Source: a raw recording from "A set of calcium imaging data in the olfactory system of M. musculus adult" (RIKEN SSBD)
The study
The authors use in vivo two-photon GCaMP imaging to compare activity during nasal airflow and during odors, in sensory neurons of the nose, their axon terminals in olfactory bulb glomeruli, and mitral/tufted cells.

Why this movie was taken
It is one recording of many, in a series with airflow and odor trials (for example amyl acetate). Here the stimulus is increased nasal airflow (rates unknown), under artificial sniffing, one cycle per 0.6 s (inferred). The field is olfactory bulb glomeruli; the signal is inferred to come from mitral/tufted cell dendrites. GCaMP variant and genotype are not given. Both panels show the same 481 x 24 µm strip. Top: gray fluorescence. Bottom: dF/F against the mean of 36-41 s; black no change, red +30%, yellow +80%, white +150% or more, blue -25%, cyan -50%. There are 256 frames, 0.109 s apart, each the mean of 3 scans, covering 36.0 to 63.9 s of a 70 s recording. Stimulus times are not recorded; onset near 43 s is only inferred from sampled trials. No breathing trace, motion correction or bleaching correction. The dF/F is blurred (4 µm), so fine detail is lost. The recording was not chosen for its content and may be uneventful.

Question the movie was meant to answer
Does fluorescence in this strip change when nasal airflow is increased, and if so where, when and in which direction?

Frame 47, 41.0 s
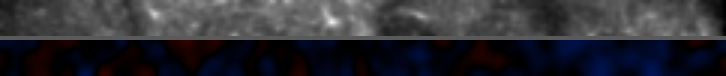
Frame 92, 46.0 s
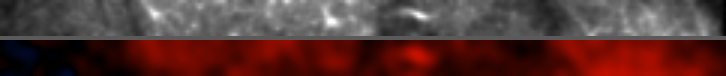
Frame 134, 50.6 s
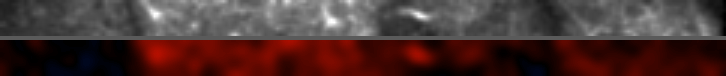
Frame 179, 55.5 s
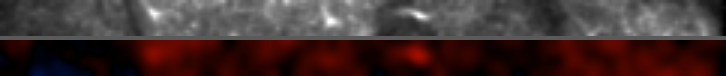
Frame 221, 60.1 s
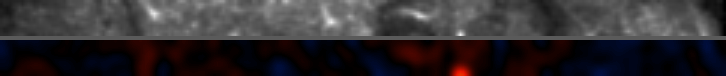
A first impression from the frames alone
The raised floor looks too large to be summed sniff pulses alone, suggesting a tonic drive. From the notes' measurements: baseline swings are about 4% peak to peak and plateau swings about 6-7%, yet the troughs rise from about -2% to +6 to +8%. At offset the signal falls from about +13% to baseline within roughly 1.5 s. My estimate: if calcium signals add linearly and decay with a time constant near 0.7-1 s, the extra 2-3% of swing should lift the floor by only about 2-4%, not 8-10%. Inference: stronger airflow may add drive that persists between sniffs (continuous flow, slow sensory current, recurrent dendritic excitation, or lingering odor). This weakens the notes' explanation that each sniff merely adds before the last has cleared. Indicator nonlinearity or slower clearance could still account for it.

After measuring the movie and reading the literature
Raised floor under airflow does not prove tonic drive
In one recording, stronger nasal airflow made calcium in two patches of the mouse olfactory bulb jump and stay up between sniffs, but overlapping sniff responses explain this about as well as a steady extra input, so the cause is undecided.

What could not be tested comes first: the indicator's decay, the flow trace, a continuous-flow trial and a replicate are all missing. The mechanism therefore stays open, and everything here is one trial of one strip.

Seen: two patches of neuropil, inferred to be mitral/tufted dendrites in glomeruli, pulse weakly with each 0.6 s sniff. At about 43.5 s their calcium signal jumps, overshoots, settles, and returns after about 56 s. In 2 of 2 patches the troughs rise far more than the swing grows: -2.2 to +7.0% against 4.8 to 7.5% in the mid patch, -2.6 to +8.2% against 4.7 to 6.7% in the right. Sniff period is unchanged, the left stretch rises under 1%, and the same strip shows no raised floor during amyl acetate. Averaging three scans removes only 5% of the swing, so processing did not make the effect.

Untested: why the floor rises. The first reader argued that summed sniffs could lift it by only 2-4%. That treats the baseline as silence. A dendrite pulsing with slow calcium clearance already carries a hidden pedestal; fits place it 12-17% below the baseline at decay 0.5-0.7 s, and scaling it 1.6- to 2-fold accounts for the rise.

A comparison that allows for correlated errors gives a mixed answer. Models without a steady term are preferred in 6 of 7 sub-blocks, three of these by 5 or less; the seventh is a tie. For whole patches, the mid favors a tonic term by 8 BIC units and the right favors a compressive signal without one by 20. Against my reading, if decay is really 0.15-0.3 s and the signal linear, a tonic term is strongly favored in both patches, and linear single-decay models with a gradual offset prefer it by 17-21. Broad pulses and steady drive are also nearly the same thing.

Both readings have precedent. Single odor inhalations give 0.8-1.3 s responses in mouse tufted and mitral cells. The nearest work, PMC3398873, separates a flow-dependent tonic part from a sniff-locked part in rat glomeruli during odor; PMC3027679 says mitral cells fire continuously under continuous flow. What remains new is at most a mouse, odor-free, within-trial flow step, and the presumed source paper, which could not be opened, may show it.

So the raised floor is real, the statement that it is too large for summed sniffs is not established, and a tonic drive is neither shown nor excluded. Steps from sniffed to continuous clean air with a flow log would decide.

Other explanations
1. Steady (tonic) airflow drive between sniffs: continuous or expiratory flow, slow sensory current, recurrent dendritic excitation. For: needed if decay is fast (0.15-0.3 s) and the signal linear; best whole-mid-patch model. Against: 6 of 7 sub-blocks and the right patch do not need it; requires a drive that fades over 0.55-0.85 s at offset. About 25%.
2. Broader sniff pulses under strong flow: modestly better than single-decay pulses without whitening (142-146 v 151 mid, 176-182 v 202-204 right). A pulse as broad as the cycle is hard to tell from steady drive. Counted inside the 70%.
3. Lingering odor in the stronger air stream: not excluded, no stimulus log. A possible source for either 1 or the main reading.
4. Motion, focus, lamp gain, color scale, changed sniff rate: under 5%.
5. Processing: the 3-scan mean keeps 95% of the sniff fundamental, so it shrinks swings by only 5% in both epochs. The 4 um blur is spatial. An unsubtracted detector offset scales floor and swing alike. The 36-41 s baseline hides the silent level, which is exactly what creates the ambiguity.

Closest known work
Nearest: PMC3398873 (opened in part). Rat voltage-dye imaging with artificial sniffing: glomerular odor responses have a tonic part plus a sniff-locked phasic part; 0 Hz flow gives only the tonic part; the tonic part depends on flow rate (little effect at 2 Hz) and the phasic part on inspired volume. Same: floor plus swing, flow as variable. Differs: odor, rat, dye.
PMC3027679 (opened in part): rat mitral/tufted units with deodorized air. 12 of 45 cells air-sensitive, 7 becoming sniff-synchronized; says mitral cells fire continuously under continuous flow (citing earlier work). Differs: spikes; no significant mean-rate change from basal to high flow.
PMC8059884 (passages): glutamate imaging on mouse mitral/tufted dendrites; many odor responses are tonic. Differs: odor.
PMC6597857 (passages): single odor inhalations give 0.8-1.3 s calcium responses, thought to shape tonic excitability across inhalations. Differs: odor, 0.25 Hz; clean-air responses rare.
PMC13116878 (passages): basal glomerular calcium depends on nasal airflow over minutes.
PMC7378796 (passages): mouse GCaMP6f sniff-locking; quotes about 150 ms decay in cortex. No flow step.
Left as new: only a mouse, odor-free, within-trial flow step with sniff-resolved calcium, possibly already in the unread source.

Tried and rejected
First color decode overstated negative values by about 24% and compressed the plateau/baseline swing ratio; replaced. The period part of a check failed and was rerun in a check.
Unwhitened BIC gaps of 60-70 in favor of tonic over single-decay pulses shrink to about 20 once residual correlation (lag-1 0.6-0.7) is allowed for.
Recovery test: large simulated tonic drive (1.1 x baseline) found in 3 of 3, moderate (0.6 x) clearly in 1 of 3, no false tonic in 3 of 3. It did not include two-speed decay or compression, so it does not show that those can be told from tonic drive.
Narrow pulses (quarter cycle) fit worse than broad ones; there tonic helps the right patch (240 v 255), not the mid (231 v 225).
Phase shift of a few tens of ms is confounded with period error. Floor rise correlates with baseline swing over 22 columns (r 0.71), but expression or dilution would do the same; columns are not independent.

